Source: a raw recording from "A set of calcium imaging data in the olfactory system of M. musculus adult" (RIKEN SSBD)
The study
Two-photon GCaMP imaging in living adult mice of olfactory sensory neurons and of mitral/tufted cell dendrites in olfactory bulb glomeruli, under controlled nasal airflow. Series vary airflow rate, odor, dilution, and periodic versus continuous airflow.

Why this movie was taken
It is one trial of many, not chosen for what it shows. The mouse is tracheotomized; GCaMP3 is in mitral/tufted cells (dendrites in glomeruli, inferred). Odor: valeraldehyde 1:100 (inferred from file label), for 12 s from about 55 s (onset inferred from other trials, not recorded), so to about 67 s. Artificial sniffing, one cycle per 0.6 s (inferred). Both panels show the same 457 x 16 µm strip, 0.66 µm per pixel. Top: fluorescence, gray. Bottom: dF/F against the mean of 48-53 s; black no change, red +30%, yellow +80%, white +150% or more, blue -25%, cyan -50%. 249 frames, 0.112 s apart, each the mean of 4 scans, cover 48.0-75.8 s of an 81 s recording. The dF/F is blurred (4 µm) and its scale can clip; detector offset is not subtracted, and motion and bleaching are uncorrected. No structures are labelled.

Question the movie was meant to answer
Does mitral/tufted cell calcium change during odor presentation with periodic airflow, and if so where in the strip and with what timing?

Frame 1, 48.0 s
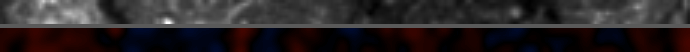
Mitral and tufted cells, the output neurons of the olfactory bulb, are being filmed where their apical dendrites branch into tufts inside glomeruli. Each glomerulus normally collects the axons of sensory neurons sharing one odorant receptor. Those axons release glutamate onto the tufts, while periglomerular and short-axon cells shape the response through inhibition. Depolarization and spikes that spread back into the tuft let calcium in, and GCaMP3 reports it with a lag of some hundreds of milliseconds. Because the mouse breathes through its trachea, a pump sets nasal airflow, which can itself drive sensory neurons mechanically in other work. The test is whether valeraldehyde, pulsed in by artificial sniffs, excites or suppresses particular glomeruli, and whether the signal follows each sniff.

For now the dendrites are at rest, about 7 s before the inferred odor onset. Resting GCaMP3 fluorescence outlines textured neuropil, strongest at one end of the strip and interrupted by dark gaps that are probably vessels or borders between glomeruli. A small, very bright spot may be a cell body or thick dendrite, yet its calcium is essentially at baseline. Elsewhere, faint patches slightly above and below baseline could be sniff-linked activity, noise or slight movement; one frame cannot separate these.

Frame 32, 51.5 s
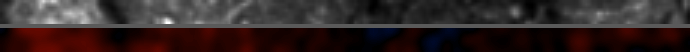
The mitral and tufted cells are still in their pre-odor state, and no glomerulus shows a sustained calcium rise, but their resting calcium already pulses once per artificial sniff. In the brightly labelled tuft, calcium swings between about +10% and -9% every 0.6 s, with crests at 48.5, 49.1, 49.7, 50.2, 50.9 and 51.5 s, up to the dark gap beside it. The far-end neuropil follows with about ±6% (crests near 49.0 and 49.7 s, lows between), so its changes are rhythmic rather than flicker. The territory beside the gap and the remaining neuropil pulse by only about 2-3%.

A rhythm at the pump's period fits dendrites weakly driven by airflow, through mechanosensitive sensory neurons or background odor. In other work, patterned airflow without added odor drives about half of glomeruli, to different degrees (PMC13116878), which would suit the unequal amplitudes. Tissue movement at the pump's period could add to it, although the outlines stay steady to well under 1 µm. Any odor response must exceed this pulsing.

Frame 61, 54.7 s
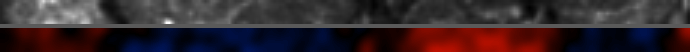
Mitral and tufted dendrites in one part of the strip have begun to respond, most likely to the first valeraldehyde reaching the nose. Calcium in a dim neuropil domain about 100 µm across leaves its narrow pre-odor range at 54.5 s, reaching about +13% on an ordinary sniff crest, sags slightly, and climbs to about +17% by 54.7 s, up to +20-25% in places. That width suits a single glomerulus. Its fine structures brighten in place, which argues against movement, and the adjoining neuropil stays near or slightly below baseline. Receptor-specific input to one glomerulus would explain such selectivity: glutamate from its sensory axons depolarizes the tufts and calcium enters. The rise precedes the inferred 55 s onset by about half a second, but that onset is only approximate; an airflow-driven event cannot yet be excluded.

The brightly labelled tuft falls about 10% below its mean at 53.6 and 54.2 s and crests at +9% at 54.5 s, so its present rise lies within its pre-odor pulsing. The mild dip in neighbouring neuropil is too small to call inhibition.

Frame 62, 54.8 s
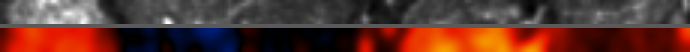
Valeraldehyde is probably now exciting a second glomerulus. In about 0.1 s, the mitral and tufted dendrites of the brightly labelled tuft go from about +6% to +34%, well above their earlier pulsing. Its fine structures brighten in place, and the signal stops at the dark gap, as expected if one glomerulus's sensory axons drive its own tufts.

The first domain climbs in the same step from about +17% to +45%, and to +60% in places. It had already been above its pre-odor range since 54.5 s, so it leads by about 0.3 s, although both territories take their steep rise together, probably with the same inhalation. Higher receptor sensitivity or stronger input could explain that lead: a faint first dose may have crossed threshold in one glomerulus only.

Neuropil between the two stays near or slightly below baseline, arguing against a global brightness change. The earlier dip there has shrunk in part, giving no support for growing inhibition. Far-end neuropil rises only to about +10%, no more than its pre-odor sniff crests, so weak input and ordinary pulsing cannot be told apart.

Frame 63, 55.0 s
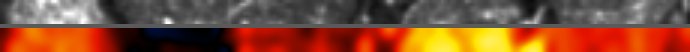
Excitation is now spreading to more mitral and tufted dendrites, as expected if a strong dose of valeraldehyde recruits several sensory inputs with different delays. Within 0.1-0.2 s, far-end neuropil goes from about +10% to +30% while its fine structures brighten in place, so the small rise I called possibly weak or out-of-focus now looks like the start of a real response.

About half of the intermediate neuropil, on the first responder's side, also climbs from baseline to roughly +20%. The half beside the brightly labelled tuft stays near or slightly below baseline. This sharp division suggests at least two glomerular territories, one still undriven, and argues against a global brightness change.

The first domain reaches about +80% and the bright tuft about +45%. The later, smaller rises probably reflect weaker or slower receptor input, though stray fluorescence or excitation relayed by local circuits could contribute. The odor probably arrived slightly before 55 s.

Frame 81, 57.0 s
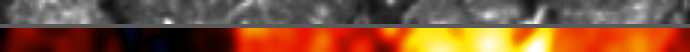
The mitral and tufted cells now split into glomeruli that hold their excitation and one that lets it go. The brightly labelled tuft crests at about +50% with the second odor-laden sniff at 55.5 s, then each crest is lower, +40% at 56.2 s and +26% at 56.7 s, leaving +12% at 57.0 s. The first responder averages about +115% across its whole width at 55.6 s and still swings between about +80% and +105%. Because its neighbours remain driven, the odor is probably still arriving, so this tuft's decay suggests adaptation of its sensory neurons or growing inhibition by periglomerular and short-axon cells. Calcium alone cannot say which.

Every driven territory now pulses at the 0.6 s sniff period: far-end dendrites swing between about +30% and +50%, high near 55.7, 56.3 and 56.9 s. Each inhalation apparently renews glutamate release before calcium and GCaMP3 can recover. The crests are staggered, the tuft first, then the first responder, the far end and last the intermediate neuropil, over about 0.2 s, which a shared movement or brightness change would not produce.

The undriven half of the intermediate neuropil averages only 0 to -4%, so lateral inhibition there is unproven.

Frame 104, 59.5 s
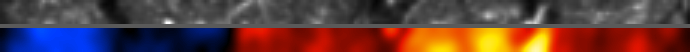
The mitral and tufted cells of the brightly labelled tuft have gone from excitation to suppression, stepping down with each sniff. Calcium there still crests at +16% at 57.3 s and +6% at 57.9 s, falls to about -15% at 58.3 s, recovers only to -2% at 58.5 s and -8% at 59.1 s, and reaches about -23% at 59.5 s, beyond its pre-odor lows. Below-baseline calcium suggests that inhibition by periglomerular or short-axon cells is shutting off resting activity, or that adapted sensory neurons no longer supply airflow-driven input. Because each inhalation still lifts calcium briefly, some sensory drive persists while the level beneath it sinks. Other glomeruli remain driven, so odor loss or general bleaching is unlikely; the tuft's outline stays in place, though a small focal shift could contribute.

The first responder and far-end dendrites also reach troughs near 58.3, 58.9 and 59.5 s, one sniff apart. Both recover between, but their sniff-averaged excitation is lower than at 57.0 s, about +80% and +30%, probably through adaptation or inhibition. The undriven intermediate neuropil averages only about 3% below baseline, so lateral inhibition there remains unproven.

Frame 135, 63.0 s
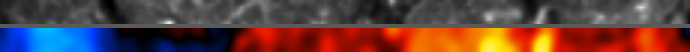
The brightly labelled tuft's mitral and tufted cells sink further into suppression while the odor still drives their neighbours. Calcium there falls gradually from about -23% to -35% by 62.5-63.0 s, staying bounded by the dark gap, and its sniff-by-sniff pulse shrinks from about ±8% early in the odor to 1-2%. Such a deep fall implies that these dendrites were substantially active before odor, and the fading pulse means that inhalations no longer get through to them. GCaMP3 usually decays faster than this, so the slow descent probably reflects sustained or growing inhibition, or progressive loss of sensory input. A gradual focal shift remains possible, although the tuft's outline largely persists.

The first responder loses strength more slowly: its sniff-averaged signal is about +65%, against about +100% near 55.5 s, with only its brightest dendrites still passing +100%. The far end swings between about +15% and +40%. Adaptation there is therefore slow and incomplete. Movement of 1-2 µm at 63.0 s makes the first responder's fine pattern briefly unreliable. The undriven neuropil averages about 3% below baseline, so strong suppression is glomerulus-specific rather than a strip-wide effect.

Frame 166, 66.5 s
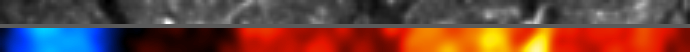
The mitral and tufted cells have settled into a split state, with one glomerulus held silent while others stay excited late in the inferred valeraldehyde pulse. Calcium in the brightly labelled tuft stops falling and holds near -37%, unchanged by the small movement at 63.0 s, and its sniff pulse has all but vanished, below 1% against about 8% before odor. This plateau argues against progressive bleaching or continuing focal drift. It would fit steady inhibition, or lost sensory input, having removed most resting activity, with GCaMP3 nearing its low-calcium floor. Because its neighbours keep pulsing, strip-wide movement cannot be the source of their rhythm.

The first responder now swings between about +40% and +65% with each sniff, roughly half its early level; past +100% applies only to its brightest dendrites. The driven intermediate neuropil swings between about +12% and +28% and the far end between +13% and +35%, so each inhalation still brings sensory drive. A larger crest at 63.5 s, just after the movement, falls on the sniff schedule. The undriven half returns to about baseline, weakening the case for lateral inhibition there. Odor removal has yet to test both states.

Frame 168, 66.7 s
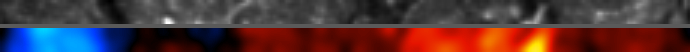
The excited glomeruli's mitral and tufted dendrites lose calcium together within about 0.2 s, so far no more than they do between any two sniffs. Far-end dendrites fall from about +30% to +13%, and the driven intermediate neuropil from about +26% to +13%. The first responder drops from nearly +60% to about +35%, though its brightest dendrites still hold about +80%. The fine structures dim in place, so calcium clearance with little renewed entry explains this better than movement.

The preceding trough, at 66.1-66.3 s, was about as deep, and this one comes 0.6 s after it, when the next is due. It lies close to the inferred end of odor at 67 s, so valeraldehyde may already be leaving the nose, but nothing yet sets this fall apart from the sniff rhythm; whether the next sniff restores them will decide.

The suppressed tuft stays near -37%, so its low state has not yet begun to lift. The undriven half is back at baseline, within its usual pulsing.

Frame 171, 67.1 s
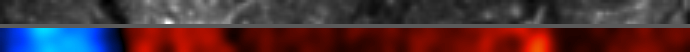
Mitral and tufted cells in the previously undriven territory now fire up just as the odor-excited glomeruli switch off, which looks like an odor-off response. Between 66.8 and 67.1 s, calcium there climbs from about +5% to +20%, starting nearest the dark gap and filling some 70 µm of neuropil whose fine structures brighten in place. Meanwhile the first responder falls from about +35% to +15%, its brightest dendrites drop to about +40%, and the crest due with this sniff does not come, so I now favor odor removal over a trough between sniffs.

Opposite changes in neighboring glomeruli argue against a shared movement or brightness artifact. The rise comes when the next inhalation is due, so it may be this glomerulus's own airflow response, much enlarged. Rebound after release from inhibition would explain the timing, reviving the lateral inhibition I had considered weakened, although calcium barely fell there during odor. A pressure change at valve switching or falling odor concentration could instead recruit its sensory neurons.

The suppressed tuft stays near -37%, so its inhibition or lost input outlasts this first withdrawal of drive.

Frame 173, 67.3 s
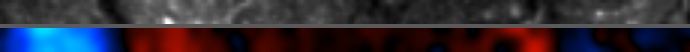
Valeraldehyde drive has probably ended: mitral and tufted dendrites in all the excited glomeruli keep losing calcium, with no sniff renewing it. The first responder falls from about +15% to +4% over most of its area, and its brightest dendrites from about +40% to +25%. The driven intermediate neuropil is down to about +4%, and the far end slips from about +9% to baseline or slightly below. That undershoot is small and patchy, so it could be noise as easily as post-odor inhibition.

The odor-off response next to the dark gap is already fading, from about +20% to +12%. It recedes first from the side away from the gap. This speed is near what GCaMP3 decay usually allows, suggesting a brief burst of calcium entry rather than steady excitation. Rebound firing or a valve pressure pulse would both fit, as would a single sniff; another rise at the next sniff would favor continuing airflow-linked input.

The suppressed tuft remains near -37%, still showing no release.

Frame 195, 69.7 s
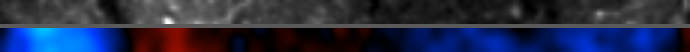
Mitral and tufted cells beside the dark gap keep responding after odor, once per sniff. Calcium there crests at about +20% at 67.7, 68.3, 68.9 and 69.5 s, near +30% around the bright spot, and falls to about +5-10% between. Together with the 67.1 s rise this is five successive crests 0.6 s apart, so my single-burst reading was wrong and a lone valve pulse is unlikely. These pulses are about twice as large as before odor and ride on a raised level. Released inhibition may be unmasking airflow-driven input, or residual valeraldehyde may be recruiting these sensory neurons.

The first responder loses its excitation by about 67.5 s, its brightest dendrites by 67.9 s, then lies flat near -10% with no sniff pulse. That silence, beside a pulsing neighbour, argues against movement as the rhythm's source. The far end pulses between about -3% and -14%, and the driven intermediate neuropil returns to baseline with small pulses. This uneven undershoot suggests post-odor inhibition or adapted sensory neurons more than uniform bleaching, though focal drift remains possible.

The suppressed tuft holds at -37% until 68.6 s, then lifts faintly with the sniffs to -31% at 69.3 s, so its suppression outlasts the odor by about two seconds.

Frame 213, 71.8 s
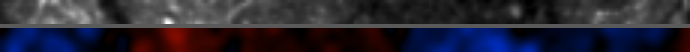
The mitral and tufted cells of the suppressed tuft are regaining their resting activity, one sniff at a time. From about -34% at 69.7 s, calcium crests at -25% at 70.0 s, -22% at 70.6 s, -14% at 71.2 s and -8% at 71.7 s, slipping back between to -31%, -27% and -23%. Both crests and lows therefore rise, and the pulse grows. Its fine dendrites reappear in place, so bleaching cannot explain the earlier fall and lasting focal drift becomes unlikely. Such slow release would fit inhibition wearing off or sensory neurons recovering from adaptation; calcium alone cannot separate them. The growing pulse at the sniff period shows that airflow-linked input is probably reaching these dendrites again.

Dendrites beside the dark gap still pulse, between about +2% and +15%, higher around the bright spot, so their after-response outlasts the tuft's strongest suppression but is weakening. Their crests follow the tuft's by about 0.1 s, as if each glomerulus kept its own delay within a shared sniff. The first responder stays flat near -10%, while the far end pulses between about -14% and -4%, nearest baseline at the last crest.

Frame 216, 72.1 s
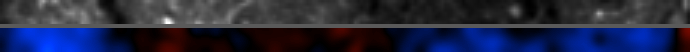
The mitral and tufted cells of the recovering tuft have regained a pulsing activity rather than a steady resting level. From about -9% just after 71.8 s, calcium falls continuously to about -20% by 72.1 s, dimming the fine dendrites in place. The crest at 71.7-71.8 s was therefore one sniff's peak, not a settled recovery. The 0.6 s spacing and a swing of about 12% resemble the pre-odor rhythm. Airflow-linked input has probably returned, with GCaMP3 decaying between inhalations, although the baseline remains low.

Dendrites beside the dark gap crest slightly later, at about +13% just before 71.9 s, then fall to about +2%, so both sides of the gap sink within the same sniff cycle. The far end falls from about -4% to -13% in the same interval, which fits the same rhythm rather than flicker. The first responder alone stays still, near -10%, so its dendrites are not yet following the airflow and a strip-wide movement or brightness change is unlikely.

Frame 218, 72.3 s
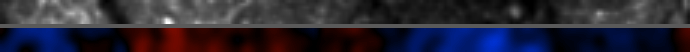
The recovering tuft's mitral and tufted cells take in calcium again as the next sniff comes due. From about -20% at 72.1 s, calcium edges up by 72.2 s and then climbs within about 0.1 s to around -6%, reaching baseline nearest the dark gap. Its fine dendrites brighten in place. A quick rise after a slower fall fits a burst of sensory input followed by GCaMP3 decay. This rise follows the one leading to the 71.7 s crest by about 0.6 s, continuing the unbroken train and strengthening the case for returning airflow-linked drive.

Dendrites across the gap rise too, from about +2% to +8%, up to +13% around the bright spot, and the far end lifts from about -13% to -4%. A shared sniff would synchronize them, though rhythmic movement could contribute. The first responder stays near -10 to -12%, so this is not a strip-wide brightness change; its sensory neurons may still be adapted, or its dendrites inhibited.

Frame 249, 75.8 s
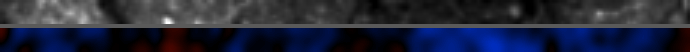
The mitral and tufted cells have largely returned to rest, although not every glomerulus has recovered. The once-suppressed tuft pulses with each sniff, and its crests pass baseline from 73.5 s, reaching about +9% at 74.8 and 75.3 s, with lows near -10%. Both its average level and its pulse size now match the pre-odor state, about eight seconds after odor probably ended; the final -5% is a low phase of that rhythm. The far end pulses in step between about +3% and -9%, averaging slightly below baseline.

The after-response beside the dark gap shrinks to pulses between baseline and about +10%, as the released or airflow-linked drive fades.

The first responder stays flat near -10%, lower only in places, with no trend toward recovery and no sniff pulse. The most strongly excited glomerulus thus keeps a lasting undershoot, probably from adapted sensory neurons or persistent inhibition. Strip-wide bleaching is unlikely, since the tuft and intermediate neuropil are back at baseline, but local bleaching or focal drift could contribute.

Overall, valeraldehyde with periodic airflow produced sustained but declining excitation, excitation turning to suppression, and an off-response in different territories, all carrying modulation at the sniff period.

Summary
Mitral and tufted cells carry the olfactory bulb's output. Their dendritic tufts receive glutamate from sensory axons and inhibition from local interneurons, and GCaMP3 reports the resulting calcium. Before odor (48-54 s), calcium pulsed every 0.6 s, about ±8% in the brightly labelled tuft, ±6% at the far end and ±3% elsewhere.

Excitation began at 54.5 s in a domain about 100 µm wide, then from 54.8 to 55.0 s in the bright tuft, the far end and half of the intermediate neuropil. The first domain peaked near +115% at 55.6 s and declined to roughly half by 66 s, still pulsing with every sniff. The bright tuft crested near +50% at 55.5 s, crossed baseline near 58 s and sank to -37%, where its pulse vanished.

The last odor-driven crest came at 66.4-66.5 s, and the one due near 67.1 s failed to appear. Previously undriven neuropil beside the dark gap instead rose to about +20%, and again with each following sniff, shrinking over seconds. The bright tuft began recovering near 69 s and was back to its pre-odor level and pulse by about 75 s. The first responder stayed flat near -10%.

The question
Yes: calcium changes during the inferred odor period, and the change depends on territory. The 54.5-55.0 s frames show excitation beginning in several territories within about 0.5 s. The 57.0-66.5 s frames show sustained but declining excitation in some and suppression of the bright tuft, while half of the intermediate neuropil stays near baseline. The 66.7-67.3 s frames show drive ending and an off-response.

The timing also has a fast component. A 0.6 s rhythm is clear before, during and after odor. Its crests are staggered across territories by about 0.2 s during odor: bright tuft, first responder, far end, intermediate neuropil. Movement is an unlikely source, because displacement is mostly below 1 µm and silent glomeruli lose the rhythm while neighbours keep it. The pump phase and odor timing were not recorded, glomerular borders are inferred, and one trial without an odor-free control cannot fully separate odor from airflow.

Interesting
1. The bright tuft switches from excitation to suppression while other tufts stay driven, and its sniff pulse disappears. Before that its crests shift from about 0.05 s behind the far end's, before odor, to about 0.12 s ahead. This could mean delayed inhibition, or adapted sensory neurons losing airflow-driven input. I am confident of the switch, since the tuft recovers in place, but not of its cause; the phase shift rests on one trial. Imaging sensory axons and tufts together, with the pump recorded, then blocking GABA receptors, would help separate these.

2. Neuropil beside the dark gap responds mainly after odor, with a crest at every sniff from 67.1 s. This could be rebound, unmasked airflow input or recruitment at falling concentration. I am sure of the rhythmic response and unsure of its mechanism. Clean-air valve switches, odor dilutions and stopping the airflow afterwards would test these.

3. The first responder's undershoot of about 10% persists without recovery from about 69 s to the end, and its small pre-odor pulse is gone, while the bright tuft recovers. It may reflect adaptation or inhibition scaled to earlier excitation. I hold this with moderate confidence: strip-wide bleaching is unlikely because other territories return to baseline, but local bleaching or focal drift is not excluded. Longer recordings, blank trials and a second odor pulse would test it.

